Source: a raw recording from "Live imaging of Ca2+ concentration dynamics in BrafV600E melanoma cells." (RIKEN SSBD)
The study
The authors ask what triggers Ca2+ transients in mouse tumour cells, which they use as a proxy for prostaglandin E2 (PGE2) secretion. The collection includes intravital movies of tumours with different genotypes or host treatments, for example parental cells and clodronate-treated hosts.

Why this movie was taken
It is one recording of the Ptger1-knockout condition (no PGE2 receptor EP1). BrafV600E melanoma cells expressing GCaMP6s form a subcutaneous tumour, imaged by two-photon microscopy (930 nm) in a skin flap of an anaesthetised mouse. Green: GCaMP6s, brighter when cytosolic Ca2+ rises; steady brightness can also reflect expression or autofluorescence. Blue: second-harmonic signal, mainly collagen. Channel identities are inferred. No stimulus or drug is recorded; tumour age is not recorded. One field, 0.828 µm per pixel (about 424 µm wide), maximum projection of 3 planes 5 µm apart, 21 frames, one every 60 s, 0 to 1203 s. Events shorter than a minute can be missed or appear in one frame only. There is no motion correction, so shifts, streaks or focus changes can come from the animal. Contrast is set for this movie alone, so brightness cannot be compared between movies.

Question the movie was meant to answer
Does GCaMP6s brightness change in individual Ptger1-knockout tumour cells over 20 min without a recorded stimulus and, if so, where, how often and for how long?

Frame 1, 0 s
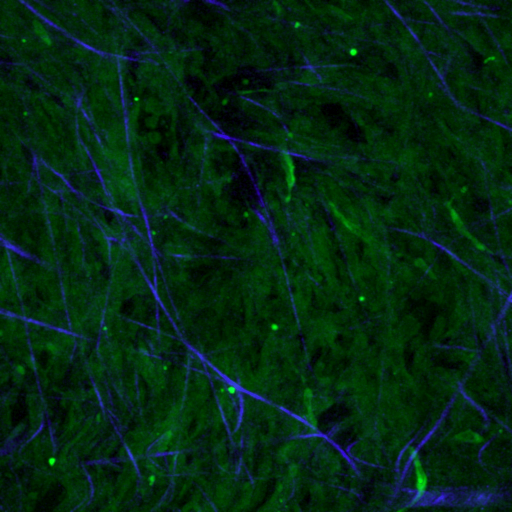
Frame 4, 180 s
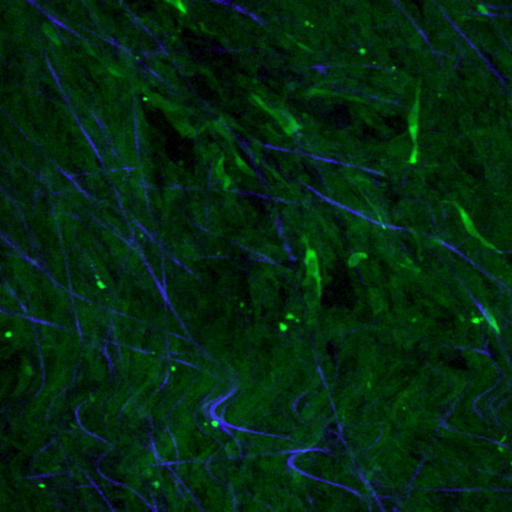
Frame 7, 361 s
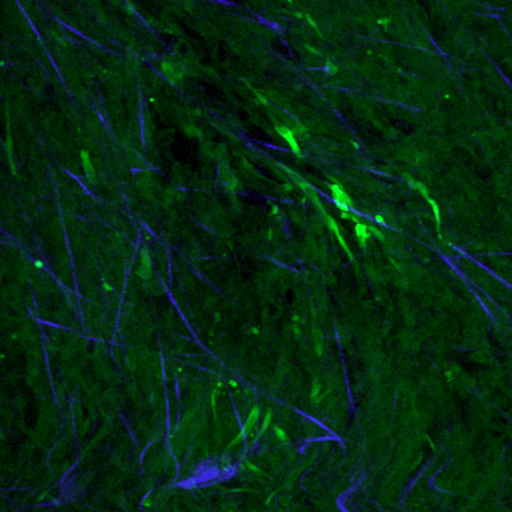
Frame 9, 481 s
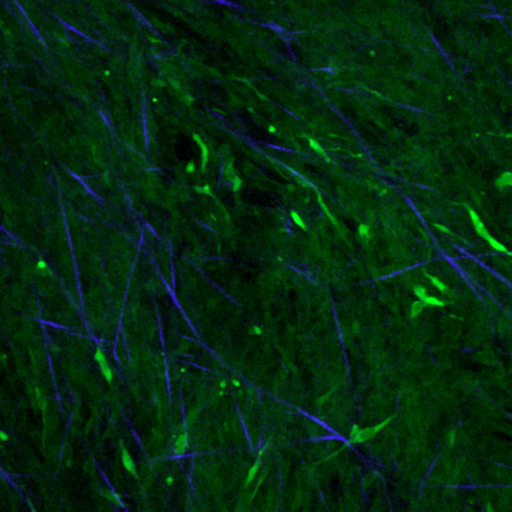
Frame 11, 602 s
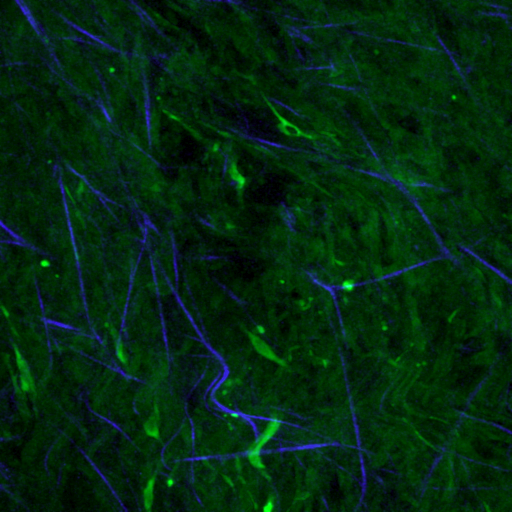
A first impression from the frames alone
One EP1-lacking cell probably has three Ca2+ episodes of different length and unequal spacing. A cell with the same site, tilt and outline is bright from 0 to 241 s, again at 481 to 541 s, and again at 1143 to 1203 s, with dark periods of about four and ten minutes. Neighbouring fibres hold their places at the key transitions. Unequal durations and gaps argue against a regular oscillator and suggest repeated noisy input or excitability in this one cell. No neighbour joins the third episode, although a cluster below the fork was bright at the time of the second, so the same cell may fire both alone and alongside a group. If real, repeated firing does not need an EP1 autocrine loop.

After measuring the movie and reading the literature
One tumour cell lights up three times
One melanoma cell from a tumour lacking the EP1 receptor very probably lit up three times in 20 minutes, and two cells that still have the receptor did the same in another movie, so the behaviour looks real but ordinary.

Without raw planes or a reference protein, two things here stay inferred: that the three bright periods belong to one cell, and that brightness means Ca2+. With that said, the first reader's observation holds. One spindle-shaped cell at the right edge of one EP1-knockout tumour movie very probably brightens three times in 20 minutes.

The tissue slides by about 30 pixels. After correction with the local texture the bright object returns to the same place with the same tilt and the same small hook at its upper tip. Its outline agrees well between episodes 1-2 and 2-3, less well between 1 and 3, where a few unrelated cells in the movie would match as well. Focus is a weak rival: at all three switches measured, tissue and collagen beside the cell match closely from one frame to the next. Averaging the dark frames does not reveal the whole cell clearly, which is expected of a dim cell but leaves room for two overlapping cells in a three-plane projection. I put one cell at about 85%.

The timing is less certain than first written. The second episode may already have begun at 421 s, but that frame registers poorly near the cell. The first and third episodes are cut by the recording. Three events, two of them cut, cannot separate a noisy rhythm from random input, so the claims about excitability and noisy input are unsupported. Neighbours were bright near the second episode and none within 83 um at the third; that is description, not evidence about communication.

Is this special to cells without EP1? Nothing here suggests so. In one parental movie filmed every 6 s, both cells I traced fire three times in 15 minutes, for about 60 to 190 s each, one of them plainly in unmoved surroundings and a single optical plane. In the other parental movie one traced cell fires at least twice. These cells were chosen as strong repeaters and give no rate. The clodronate movies could not be judged.

The cell dims from its distal end in all three episodes. I tested whether parental cells do the same; the two with three episodes did not keep a fixed order, so I treat this as a curiosity of one cell.

The record has no paper text, and the likely source, Konishi et al. 2021, was not read. The nearest paper I opened, the authors' review, reports these transients in melanoma, their dependence on Gq and thromboxane A2 as the major ligand; a later paper calls them frequent. Repeats without EP1 fit that account. What is left as new is a single-cell example; its cause is untested.

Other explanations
1) Two or three overlapping cells (about 10%). For: dense field, 3-plane projection, 11 of 60 shifted sites in this movie also counted as repeats, f3-f20 overlap not exceptional. Against: registered position plus hook and angle; 2 of 193 other objects match shape and angle even before position is required.
2) Leaving and re-entering focus (about 3%). For: collagen differs between episodes. Against: each switch occurs with matched tissue.
3) Several brief spikes sampled once a minute. Cannot be excluded; does not change the count of bright periods. Parental plateaus of 60-186 s make long rises plausible.
4) Shared field-wide pulse. Against: no bright neighbour within 83 um in f20-21. A top-edge object is also on in f20-21 and f3-6, but on in f12-13 when this cell is dark.
5) PGE2 feedback through other receptors, TXA2 or host signals: untested.

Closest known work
PMC9903460 (opened, passages), nearest: authors' review. Same: GCaMP6s melanoma in vivo, Ca2+ transients, Gnaq dependence, endothelial TXA2. Differs: no Ptger1 result and no single-cell repeat intervals in the passages read. Left as new: one single-cell trace of three rises in an EP1-knockout tumour.
PMC10945702 (opened, passages): same group; frequent transients and repetitive PGE2 secretion stated for melanoma, citing Konishi 2021. Its own data are MDCK cells and epidermis.
PMC11496778 (not opened): Ca2+-driven PGE2 discharge from engineered cells.
PMC4991353 (not opened): review of store-operated Ca2+ entry in melanoma; a lead only.

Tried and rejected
Collagen-only registration across the whole movie failed (r about 0.2 early vs late); green texture used. Automatic repeat scan: real vs shifted-site null was main 17/60 vs 11/60, clodronate N3 27/60 vs 25/60, N2 5/60 vs 4/60, so it gives no usable rate in 60 s movies; parental 6 s movies 5/12 vs 0/12 and 12/35 vs 3/35, counting detections, not unique cells. Fixed head-last dimming as a general feature: tested in parental cells and not found; last-frame end ratios were 0.92, 1.22, 0.77 in one cell and 1.02, 0.46, 1.10 in the other. First registration script failed on an argument.

